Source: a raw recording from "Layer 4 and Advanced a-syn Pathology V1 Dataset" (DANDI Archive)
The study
Alpha-synuclein preformed fibrils, which seed Lewy-like aggregates, were injected into mouse primary visual cortex (V1), and neuronal calcium was imaged there in vivo, in layer 4 (Scnn1a-Cre:GCaMP8s mice, 3-6 months after injection) and at an advanced stage (Thy1-jRGECO1a mice, 11-13 months).

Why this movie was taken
It is one of many runs collected to follow V1 activity; nobody chose it for what it shows, and it may be uneventful. It is a spontaneous run, with no stimulus stated, in live Thy1-jRGECO1a mouse 1165, 13 months after injection. Whether this mouse got fibrils or was a control is not stated. Two-photon imaging shows jRGECO1a, a red calcium indicator in excitatory neurons that brightens when they fire; it does not label aggregates. Left: fluorescence, fixed contrast. Right: dF/F above each pixel's 30th percentile in this clip, 0% (black) to +15% (white); fine speckle is noise and embossed edges are tissue motion. The clip is 59.6 s, 150 frames, from raw frames 1667-2266 of 3000 (10 Hz), 4 averaged per frame, rigidly aligned (largest shift 5 px) and smoothed in space and time, so brief events are blunted. Bleaching is uncorrected. Scale not recorded; the picture may be rotated or mirrored.

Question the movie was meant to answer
Does fluorescence change in this field without a stated stimulus, and if so where and when, and can any change be told from noise or tissue motion?

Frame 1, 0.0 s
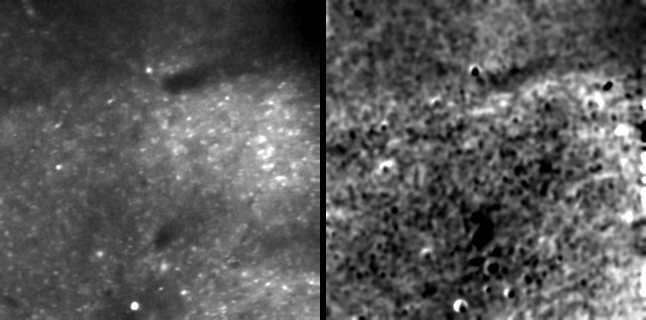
The tissue is a living patch of mouse V1, where excitatory neurons carry jRGECO1a. When these cells fire, calcium enters through voltage-gated channels, binds the indicator and brightens it, then is pumped out; in Thy1-jRGECO1a mice the somatic signal in V1 halves about 0.1-0.2 s after a response ends (PMC6181368), so a rise lasting a second implies continued activity. Cell bodies would therefore flash as compact spots, while their intermingled dendrites and axons, the neuropil, would brighten diffusely when many cells fire together. Without a stated stimulus, any activity should come from ongoing cortical and thalamic input and the animal's arousal state. In other work, alpha-synuclein aggregates disturb synapses and firing, but this mouse's treatment is unknown and aggregates are unlabelled.

At this moment the neuropil holds a diffuse baseline signal, strongest in one patch, with few distinct cell bodies. Elongated dark gaps are probably blood vessels, which lack indicator and absorb light. The many small, steady-looking puncta may be unresponsive indicator held in lysosomes (PMC4846379), or age-related lipofuscin, rather than firing cells. No neuron is convincingly active yet: in dF/F, the brightest puncta carry paired light and dark crescents, the signature of tissue displacement, and the strong lateral-edge signal comes from a strip that the displacement carried out of the field. The broader rise across the bright patch and beside the vessel could be neuropil activity, displacement or early unbleached fluorescence; its time course must decide.

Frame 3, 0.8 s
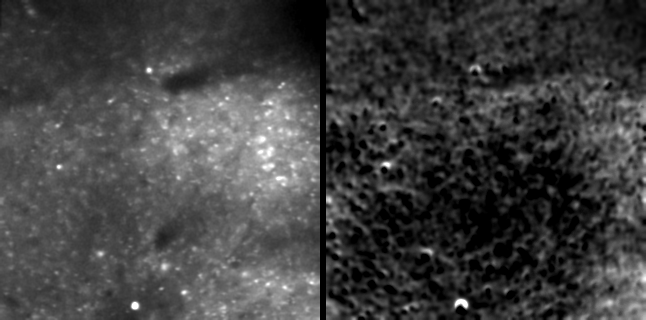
The neuropil loses signal across most of the field within 0.8 s, mainly in the second half of the interval, and no cell body flashes. A volley of shared synaptic input ending would look like this, because jRGECO1a dims within a few tenths of a second once firing stops. Tissue movement is at least as likely: the lateral-edge signal collapses at the same time, the dark dF/F patch over the lower probable vessel evens out, and thin, neurite-like streaks come into view beside the upper vessel, as if the plane had shifted slightly in depth. The puncta are also about 5% weaker in contrast than usual throughout, as expected of tissue blurred or out of its usual plane, and the brightest still carry crescents.

The earlier suggestion of early unbleached fluorescence now looks weak: this clip starts about 167 s into the run, and bleaching should not fall this abruptly. A decline in neuropil activity is therefore possible but not separable from motion here.

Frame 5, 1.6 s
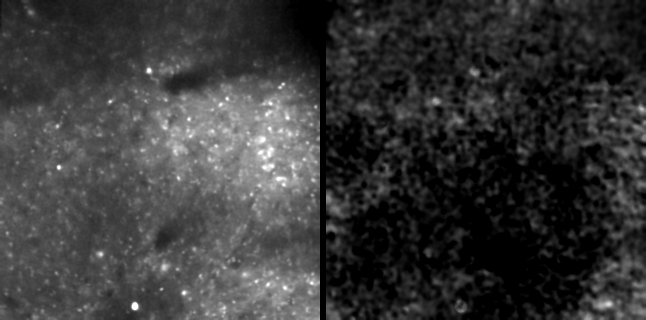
The tissue settles back toward its usual position while the neuropil sinks to its baseline, and no neuron fires visibly. The crescents on the brightest puncta weaken by 1.2 s and have largely gone by 1.6 s, leaving faint rings or spots. The thin streaks beside the upper vessel also fade from view, which fits the imaging plane returning to its earlier depth and supports displacement as a major part of the opening signal.

The decline is uneven: the central neuropil is already mostly dark at 1.2 s, whereas a diffuse signal on the bright patch's outer side persists and then weakens by 1.6 s. jRGECO1a releasing calcium after a shared burst of input could produce such a tail, but so could uneven tissue relaxation, and fine banding within it at 1.6 s suggests residual motion during scanning. A similar rise while the puncta stay crescent-free would be better evidence of neuropil activity.

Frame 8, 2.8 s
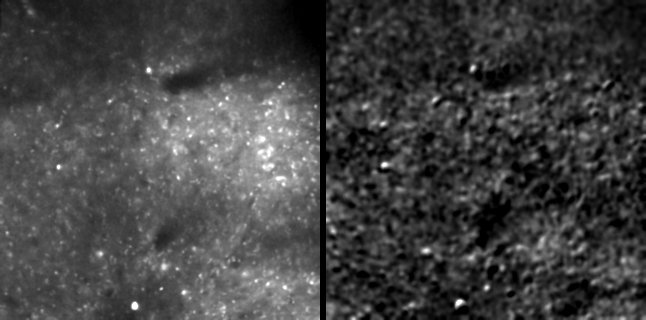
The tissue shifts again, and this displacement, rather than firing, best explains most of the new dF/F contrast. The tail at the bright patch's outer side is mostly gone by 2.0 s, when the neuropil is near baseline. By 2.4 s the brightest puncta regain one-sided light and dark crescents, which sharpen by 2.8 s as embossing spreads across the field. Dark patches appear at both probable vessels at the same time. Vessel dilation could darken them by absorbing more light, but the shared timing favours vessel edges moving over their usual surroundings.

Beside the lower vessel, a diffuse patch brightens with fine streaks running through it, probably dendrites or axons. Calcium entry into these neurites is possible, but a small depth change bringing them into focus is at least as likely. No cell body flashes. The displacement lasts at least 0.4 s, longer than a mouse heartbeat, so a body movement or postural shift is a plausible cause, though the animal's behaviour is not shown.

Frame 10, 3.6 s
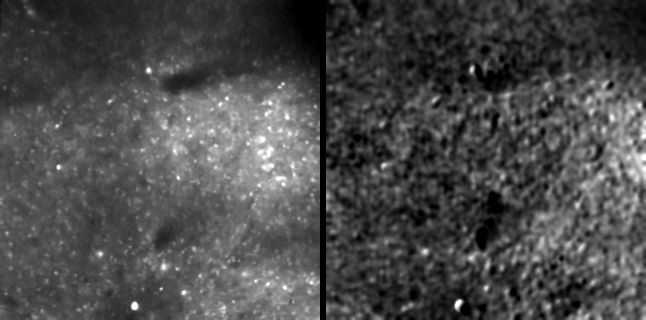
The neuropil on the outer side of the bright patch brightens again, the best candidate so far for shared activity, though movement still accompanies it. The rise is faint at 3.2 s and clear by 3.6 s, grading inward from the lateral edge and down toward the tissue beside the lower vessel, while the opposite half of the field stays near baseline. A volley of synaptic input or local spiking could load many dendrites and axons with calcium and give this diffuse signal without any single cell body flashing, and none does.

The rise does not simply follow the displacement: crescents on several puncta in the opposite half weaken as it grows. However, the brightest punctum keeps its light and dark sides, so the tissue may be tilting or shearing, and the strongest signal again hugs the edge, where alignment is least reliable. The lower vessel's dark patch becomes more compact and persists, so dilation is possible but unproven.

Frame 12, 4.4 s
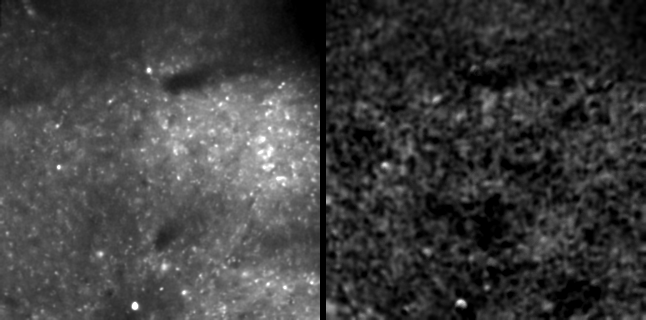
The neuropil on the bright patch's outer side returns to near baseline within 0.8 s, and no cell body flashes. The edge signal has dropped clearly by 4.0 s, while the crescents and the lower vessel's compact dark patch persist. By 4.4 s most crescents have faded and the vessel patch has broken into a weaker, diffuse shadow. Calcium clearance after a brief shared burst could give this fall, since jRGECO1a dims within a few tenths of a second, faster than these averaged frames resolve, but the tissue is also settling back, so its speed cannot decide.

The lower vessel argues against the dilation I considered: in other work, cortical vessels usually relax over seconds, whereas this contrast largely goes within 0.4 s, as expected if its edges slid back into place. A faint patch of neuropil beside that vessel remains above baseline; it could be residual calcium or incomplete refocusing. This second rise and fall, like the opening one, accompanies displacement, which weakens it as evidence of firing.

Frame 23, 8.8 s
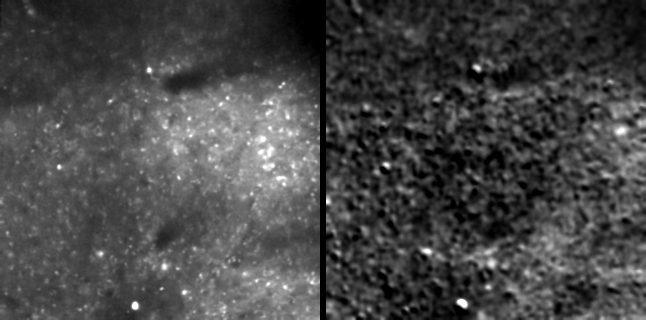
The neuropil stays near baseline for about 3.5 s, apart from a diffuse rise of about 1% near 6.4-6.8 s, then brightens along the bright patch's outer side and beside the lower vessel for a third time, again as the tissue moves. Between 4.4 and 8.0 s only small shifts recur, with the punctum by the upper vessel gaining a light side by 6.0 s. The faint patch beside the lower vessel lingers to at least 7.2 s, too long for calcium left from one brief burst, so a changed focus now seems likelier.

By 8.8 s, embossing covers much of the field as the signal climbs by about 4% within 0.8 s. The puncta gain about 4% in contrast at the same time, so better focus could explain much of this diffuse rise. Yet movement need not exclude firing: in other work, arousal transiently depolarises mouse V1 (PMC5883328), although in darkness most excitatory cells ignore locomotion (PMC5030095).

A compact spot at the patch's outer margin brightens by about 12%, roughly 7% more than its surroundings, with the size of a cell body. This is the first credible cell-body response, though a structure moving into focus is not excluded. A fainter, broader spot also emerges beyond the upper vessel.

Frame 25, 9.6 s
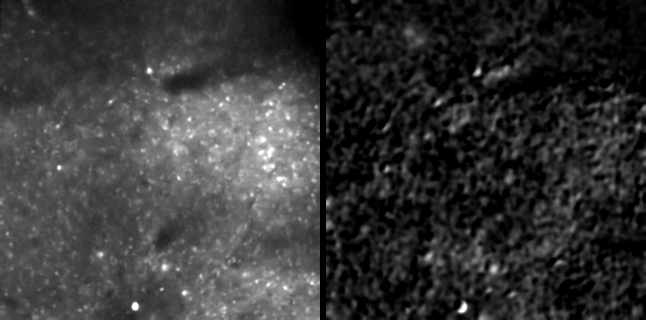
The neuropil loses its third rise within 0.8 s as the tissue swings past its usual position, so focus and displacement again explain the fall at least as well as calcium clearance. The signal on the bright patch's outer side and beside the lower vessel weakens by 9.2 s and is mostly gone by 9.6 s. The tissue has not simply settled: the lowest bright punctum now carries its light crescent on the opposite side, and the upper vessel's light and dark borders have swapped, as if the cortex rebounded.

The compact spot at the patch's outer margin weakens by 9.2 s and is lost by 9.6 s. A single cell-body transient should fade this quickly, because jRGECO1a dims within a few tenths of a second once firing stops, so the loss does not count against firing; a repeat from a different tissue position would support it.

Beyond the upper vessel, the faint, soft-edged spot peaks at 9.2 s, about 7% above its surroundings, and is only slightly weaker at 9.6 s. It has no obvious dark partner and holds its place while the tissue reverses, which suits a weakly active or out-of-focus cell better than sideways motion, though a depth change remains possible.

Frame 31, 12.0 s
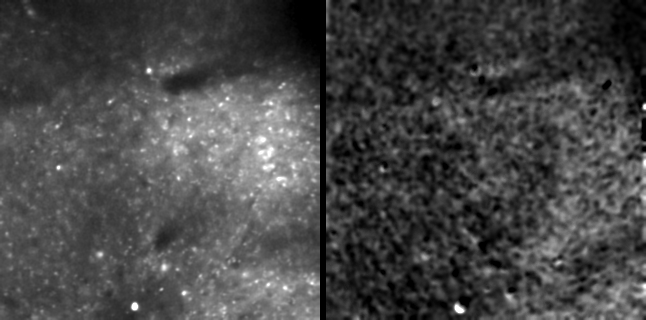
The neuropil on the bright patch's outer side and beside the lower vessel begins a fourth rise, and its onset is the best hint of shared activity so far. The tissue first ends its rebound: crescents and vessel-edge contrast persist at 10.0 s, weaken sharply by 10.4 s, and the field then stays near baseline to 11.2 s, with only a small light side returning on the lowest bright punctum. The soft spot beyond the upper vessel halves by 10.0 s, while the tissue is still displaced, and is nearly gone by 10.4 s. Its fall therefore starts before the settling, as fading calcium in an active cell would allow, although focus is not excluded.

By 11.6 s the neuropil brightens faintly while the lowest punctum shows a nearly even ring, as expected if many dendrites and axons were taking up calcium with little sideways shift. However, temporal smoothing could carry the next movement backward, and a depth change could leave a ring. By 12.0 s the rise is strong, but the crescent and edge artefacts have returned, so firing and displacement are again mixed.

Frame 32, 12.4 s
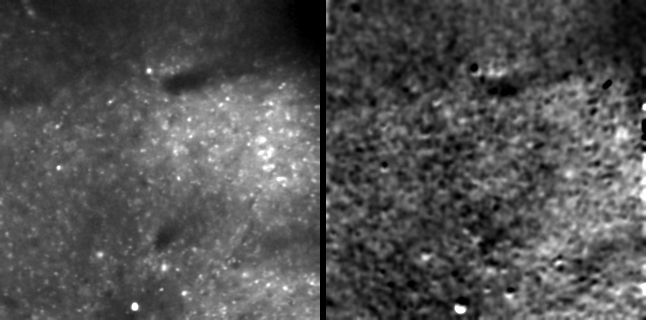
The neuropil's fourth rise reaches further into the bright patch over 0.4 s, but the tissue moves further too, so the hint of shared firing at its onset gets no cleaner support. The upper vessel now has a sharp light border on one side and a dark one on the other, and the neighbouring punctum turns dark, as expected when structures slide off their usual positions.

Two compact spots emerge within the rise: one at the patch's outer margin and a rounder one further inward. Each brightens by about 12%, some 6-7% more than the tissue around it, has the size of a cell body and lacks an obvious dark partner, so calcium entering two firing cell bodies is the likeliest reading. The margin spot is in the same place as the one at 8.8 s. The tissue was then displaced in the opposite direction along one axis, so one repeated sideways movement cannot have produced it twice; a cell that fired in both rises would. The inner spot has not been seen before, and a depth change could still contribute to both.

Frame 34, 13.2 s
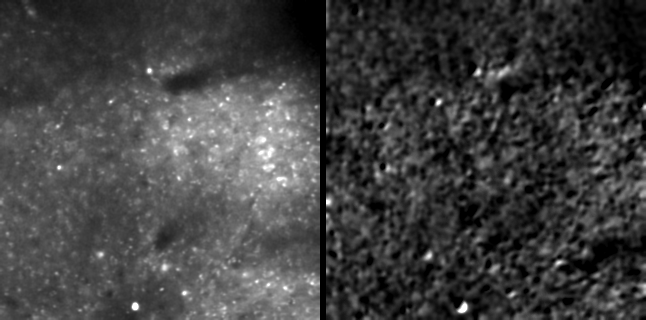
The neuropil loses its fourth rise over 0.8 s, and the first part of this fall is slightly better evidence for calcium clearance than earlier ones. By 12.8 s the diffuse signal and both compact spots have weakened, while the crescent on the lowest bright punctum and the upper vessel's paired borders barely change. Dendrites and axons pumping out calcium after a shared burst could dim this way, but so could the tissue returning in depth, which crescents report poorly.

By 13.2 s about a third of the rise remains on the patch's outer side, and the tissue has moved again: the punctum beside the upper vessel turns from dark to light, and the lowest one's crescent rotates. The margin spot has largely gone and the inner one is fading. Such brief transients, about 1 s wide in these smoothed frames, are what jRGECO1a should show when a cell body fires once or a few times.

A dim band lateral to the lower vessel darkens progressively. It may be an out-of-focus vessel absorbing more light as it dilates or shifts; whether it outlasts the movement should help distinguish these.

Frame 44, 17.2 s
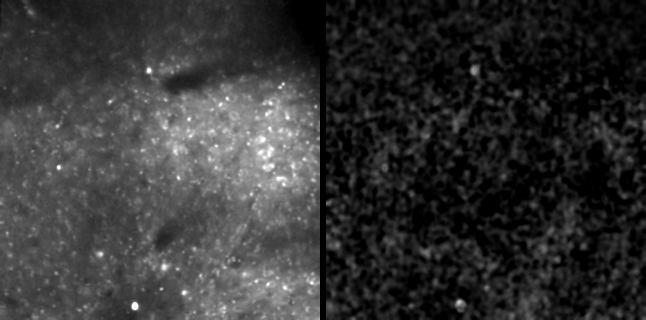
The neuropil returns to baseline and then shows only weak, short-lived rises, with no cell body flashing. At 14.4 s a faint, diffuse brightening spreads over the bright patch and the tissue beside the lower vessel while the lowest punctum carries a nearly even ring rather than a crescent. This comes closest to the crescent-free rise I wanted as evidence of shared calcium entry into dendrites and axons. A similar ring at 17.2 s accompanies very dark neuropil, so whatever makes the ring does not by itself brighten the field. The rise is small, though, and a slight depth change could still cause it.

From 15.2 to 16.4 s the crescents return and a soft patch lateral to the lower vessel brightens, so displacement is again mixed in; it is mostly gone by 17.2 s.

The dim band lateral to that vessel loses its darkening by 14.4 s, partly regains it with the movement at 15.2 s, then loses it again, which favours shifting over vessel dilation.

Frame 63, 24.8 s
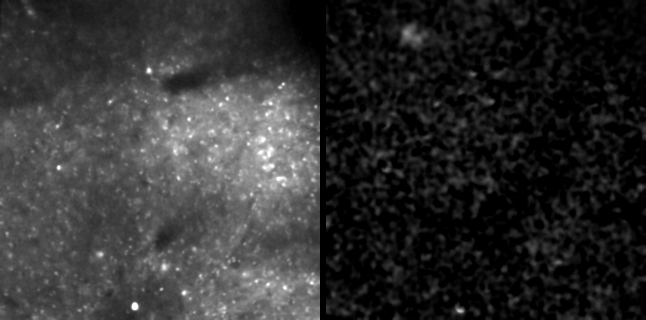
A lasting, local response appears beyond the upper vessel: a soft, compact spot begins near 18.0 s, is clear by 18.4 s and peaks near 20.8 s, about 13% above its surroundings, then dips, recovers at 24.0 s and remains visible at 24.8 s. It occupies the same place as the spot at 9.2 s, and nothing else in the field follows its course, so a general shift in focus or illumination explains its appearance poorly. jRGECO1a clears calcium faster than this, so one cell would have to fire repeatedly. The spot's dips coincide with tissue displacement along one axis, so they are poor evidence of pauses in firing. It is much broader than the puncta and about twice as long as the soma-sized flashes in another run of this mouse. An out-of-focus cell or two neighbouring cells would fit, and no matching soma shows in the fluorescence; local depth change or shading by an overlying vessel is not excluded.

The neuropil outside the bright patch and beside the lower vessel also brightens weakly, by 1-3%, near 18.8 and 23.2 s. The second rise fades by 24.0 s, modestly supporting brief shared activity.

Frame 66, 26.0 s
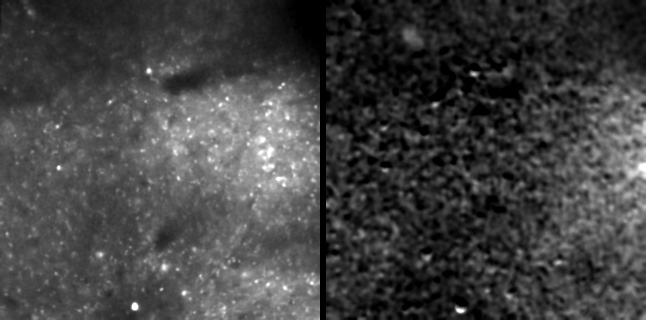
The neuropil brightens for a fifth time, and this rise separates from displacement better than any before. The tissue moves first: by 25.2 s the lowest punctum and the one beside the upper vessel sharpen into one-sided crescents, while the neuropil stays near baseline. A faint rise shows at 25.6 s, then the signal climbs by about 4% within 0.4 s, strongest at the bright patch's outer side and weaker across much of the field, although the crescents barely change in that step. The puncta gain only about 1% in contrast. A depth shift large enough to brighten smooth neuropil this much should have altered such small structures more, so dendrites and axons loading calcium together, perhaps in an arousal-linked burst, now fit better; a tilt or uneven shading is not excluded. The brightest focus touches the lateral edge, so it cannot be taken as a firing cell body.

The soft spot beyond the upper vessel persists, somewhat weaker, and does not rise with the neuropil. Its signal therefore has a separate cause, still possibly one repeatedly firing cell.

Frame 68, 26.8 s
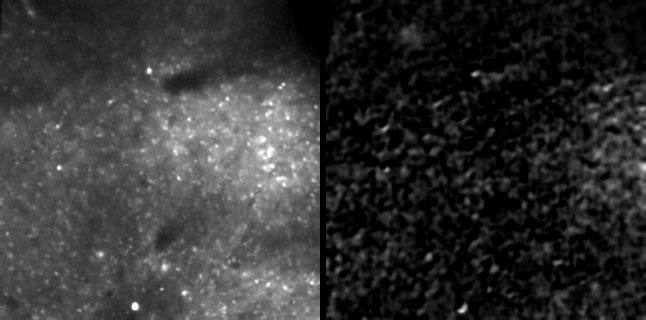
The neuropil's fifth rise peaks and then collapses in a way that calcium clearance explains better than refocusing. From 26.0 to 26.4 s the signal becomes more concentrated on the bright patch's outer side while tissue further inward dims slightly, so dendrites and axons do not brighten or fade together. By 26.8 s most of the field is near baseline, with a weak remnant laterally, as expected when jRGECO1a loses calcium after a local burst. The lowest punctum's crescent rotates during the steep fall, so the tissue moves then too, but the puncta change contrast by only about 1% while the outer neuropil loses more than half its rise.

Two compact spots stand out in the patch at 26.4 s. The upper one overlies a bright clump in the fluorescence and has a dark arc beside it, so displacement probably explains it. The lower one, about the size of a cell body, brightens by some 10%, about 5% more than its surroundings, and has weakened by 26.8 s, as a brief cell-body transient would.

The soft spot beyond the upper vessel weakens in the same fall. A pause in that cell's firing is possible, but the shared timing makes a focus change harder to dismiss.

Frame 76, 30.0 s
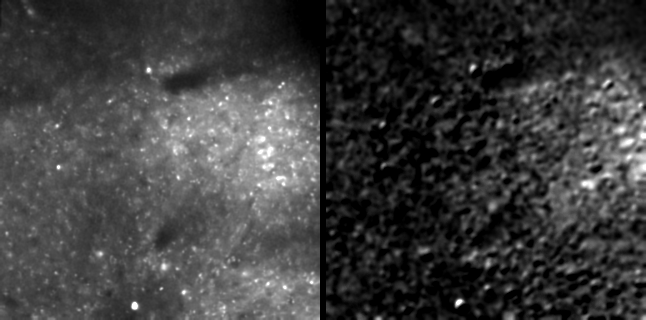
The neuropil brightens for a sixth time, and the longer delay after movement begins strengthens the case for shared activity. Neuropil signal first falls to or below baseline across nearly the whole field at 27.2 s. The tissue then shifts from 28.0 s, embossing the field and lighting one side of the puncta by 28.4 s, yet the bright patch's outer side gains only modest signal through 28.8 s. It rises faintly by 29.6 s, then steeply within 0.4 s. Dendrites and axons loading calcium during an arousal-linked burst would explain this lag, but the lowest punctum's crescent changes during the climb, so a second tilt or depth shift remains possible. Most small bright spots within the patch grow from crescent edges. One does not: the lower spot of 26.4 s flashes again at 30.0 s, by about 15%, with the tissue now displaced the opposite way along one axis, so it is a good candidate for a firing cell body.

Between the bright patch and the lower vessel, a different compact spot switches on at 28.0-28.4 s with the tissue jump and holds at about 7% above its earlier level. A cell or neurite loaded with calcium is possible, but the timing also suits a small structure moved into view.

The soft spot beyond the upper vessel survives the 27.2 s low and is faint from 28.8 s.

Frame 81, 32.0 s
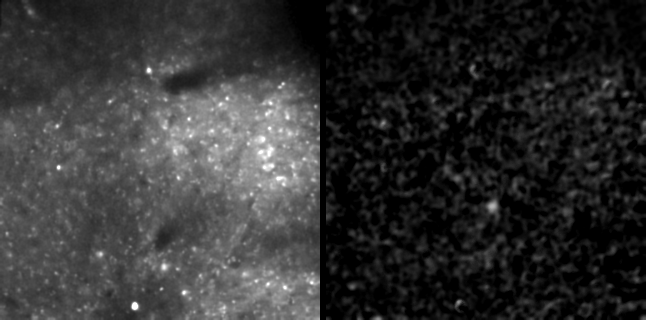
The neuropil gives another clear sign of shared activity: a seventh rise that comes after the tissue has largely settled. The sixth rise weakens by 30.4 s, and by 30.8 s the embossing is nearly gone, leaving a smooth glow of several percent on the bright patch's outer side. That glow climbs again to about 7% by 31.2 s without crescents on the patch's puncta, then falls to near baseline by 32.0 s. Many dendrites and axons loading calcium together, then clearing it, would give this smooth signal and its speed. The puncta change contrast by only about 1% during the climb, so a depth shift large enough to explain it is unlikely, and sideways movement explains little. It is still strongest toward the lateral edge, so uneven tilt or shading is not fully excluded. Some calcium may therefore have contributed to earlier, motion-mixed rises.

Between the bright patch and the lower vessel, the compact spot that appeared with the earlier jump stays on after the tissue settles, becoming rounder by 32.0 s as the neuropil darkens. It has no dark partner, so it may be a separately active cell body or dendrite segment, although a lasting local change in focus or shading is not excluded.

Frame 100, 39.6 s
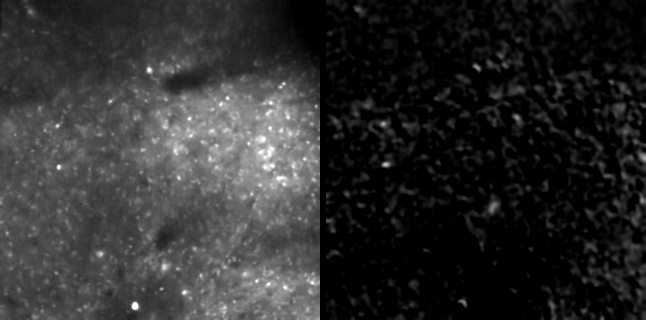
The compact spot between the bright patch and the lower vessel holds a nearly constant level, which is unlike ordinary firing. It stays in place through 39.6 s, about 7-10% above its level before it appeared, while the lowest punctum's crescent swings from one side to the other, so sideways displacement explains it poorly. At 36.0 s it looks weaker, but the surrounding tissue dims by as much, so its own excess is unchanged. jRGECO1a would need sustained calcium or steady firing to hold such a plateau. The spot has no clear soma in the fluorescence, so a neurite left in changed focus or altered shading by the nearby vessel remains possible.

The neuropil below and beside the lower vessel brightens weakly at 33.2-34.0 s, partly with embossing. It then brightens laterally at 37.2 s, just after a second bout of embossing subsides, and fades unevenly by 39.6 s. Shared calcium entry would fit, but part of the lateral edge had left the field at 37.2 s, so this rise is mixed with displacement.

Around the lower vessel, the neuropil is near or below baseline from 38.4 s, probably through defocus or greater blood absorption; the spot's persistence there separates it from the surrounding neuropil.

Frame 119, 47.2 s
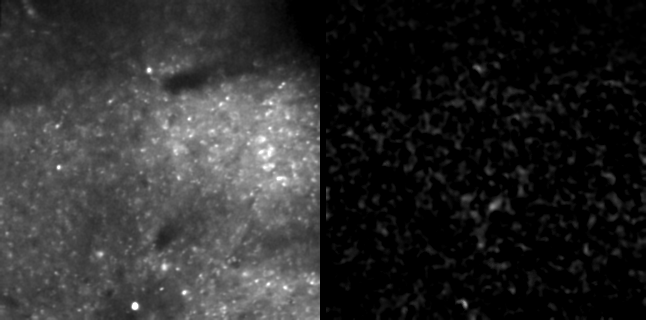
The neuropil brightens by only about 2% across nearly the whole field at 42.0 s, then drops by 43.2 s to 1-2% below its earlier level, most deeply around the lower vessel. A similarly weak, more lateral rise precedes it at 40.0 s. Unlike the strong earlier rises, the one at 42.0 s is not weighted to the lateral edge and embossing is slight. Dendrites and axons loading calcium together in a widespread network event would fit, but at this size so would a change in illumination or a small shift, since a little of the lateral edge leaves the field. The puncta keep their contrast through the dip, so defocus is not favoured; since blood volume often rises a second or two after activity in other work, greater absorption is possible, though neither vessel visibly widens. The field recovers by 44.0 s, dips again by about 1% near 45.2 s, and a weak rise beside the lower vessel near 46.4 s fades by 47.2 s.

The compact spot between patch and vessel seems almost to vanish in the dip, but mostly because the tissue around it dims; it keeps about three quarters of its excess and stays in place. A plateau of about 19 s without discrete flashes makes a lasting change in focus or shading at least as likely as a repeatedly firing cell.

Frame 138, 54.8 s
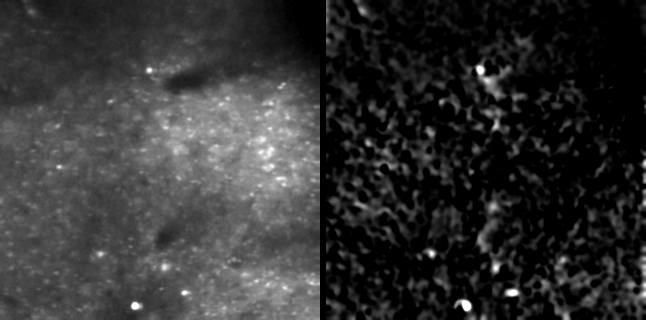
The cortex moves more vigorously than at any earlier point in the clip, and this displacement, rather than firing, explains most of the late dF/F signal. Until 52.4 s the neuropil is mostly close to baseline. A faint glow of about 1% appears around the lower vessel at 48.4 s and spreads toward the bright patch by 49.2 s. A clearer, smooth rise of about 3-4% peaks on the patch's outer side at 50.8 s and is mostly gone by 51.2 s. The puncta do not gain contrast during it, so brief shared calcium entry is plausible, although it again hugs the lateral edge. By 53.6 s the puncta smear along one axis, and many dim into dark round holes in dF/F while the tissue between them brightens; by 54.4 s they have lost about 30% of their contrast. Puncta cannot redistribute like this by releasing calcium; rapid movement within each averaged frame, perhaps with defocus, would do it. The smearing persists at 54.8 s, so sustained body movement is plausible, and any accompanying arousal-linked firing would be hidden.

The compact spot above the lower vessel stays in place throughout, without discrete flashes. Signal now also fills part of that vessel's shadow, so changed focus or shading remains at least as likely as a repeatedly firing cell.

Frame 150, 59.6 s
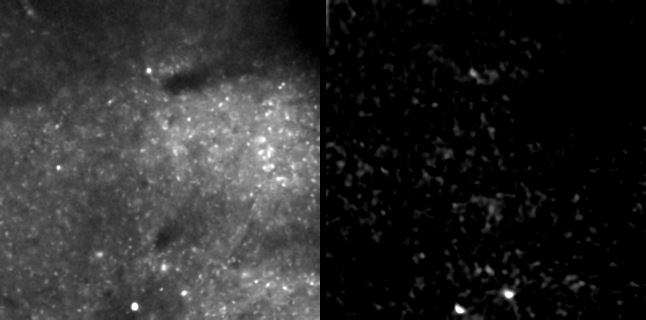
The cortex settles from its vigorous movement by 55.6 s: the puncta become compact again and most of the mottled dF/F signal collapses, confirming that smearing produced it. A faint, diffuse rise of about 2% then appears at 56.0-56.4 s, mainly around and below the lower vessel and across the side opposite the bright patch. It weakens by 57.2 s, reappears more locally at 58.0 s and is gone by 58.8 s. Local dendrites and axons loading and clearing calcium would fit this smooth, brief signal. However, the lowest puncta keep shifted bright sides, so the tissue has not fully returned, and focus or vessel shading could also contribute.

The bright patch's outer side stays below baseline, but this says little about firing: neuropil and punctum contrast alike had lost about 3% before the movement, as slow bleaching or drift would cause. The compact spot above the lower vessel holds until 58.8 s and only blurs in the last frame, when the puncta lose contrast too, so that change does not identify it.

Across the clip, shared neuropil activity is best supported near 26 and 31 s. The best candidates for firing cell bodies are the brief, recurring spots in the bright patch, at 8.8 and 12.4 s and at 26.4 and 30.0 s; without a depth reference, none is proven.

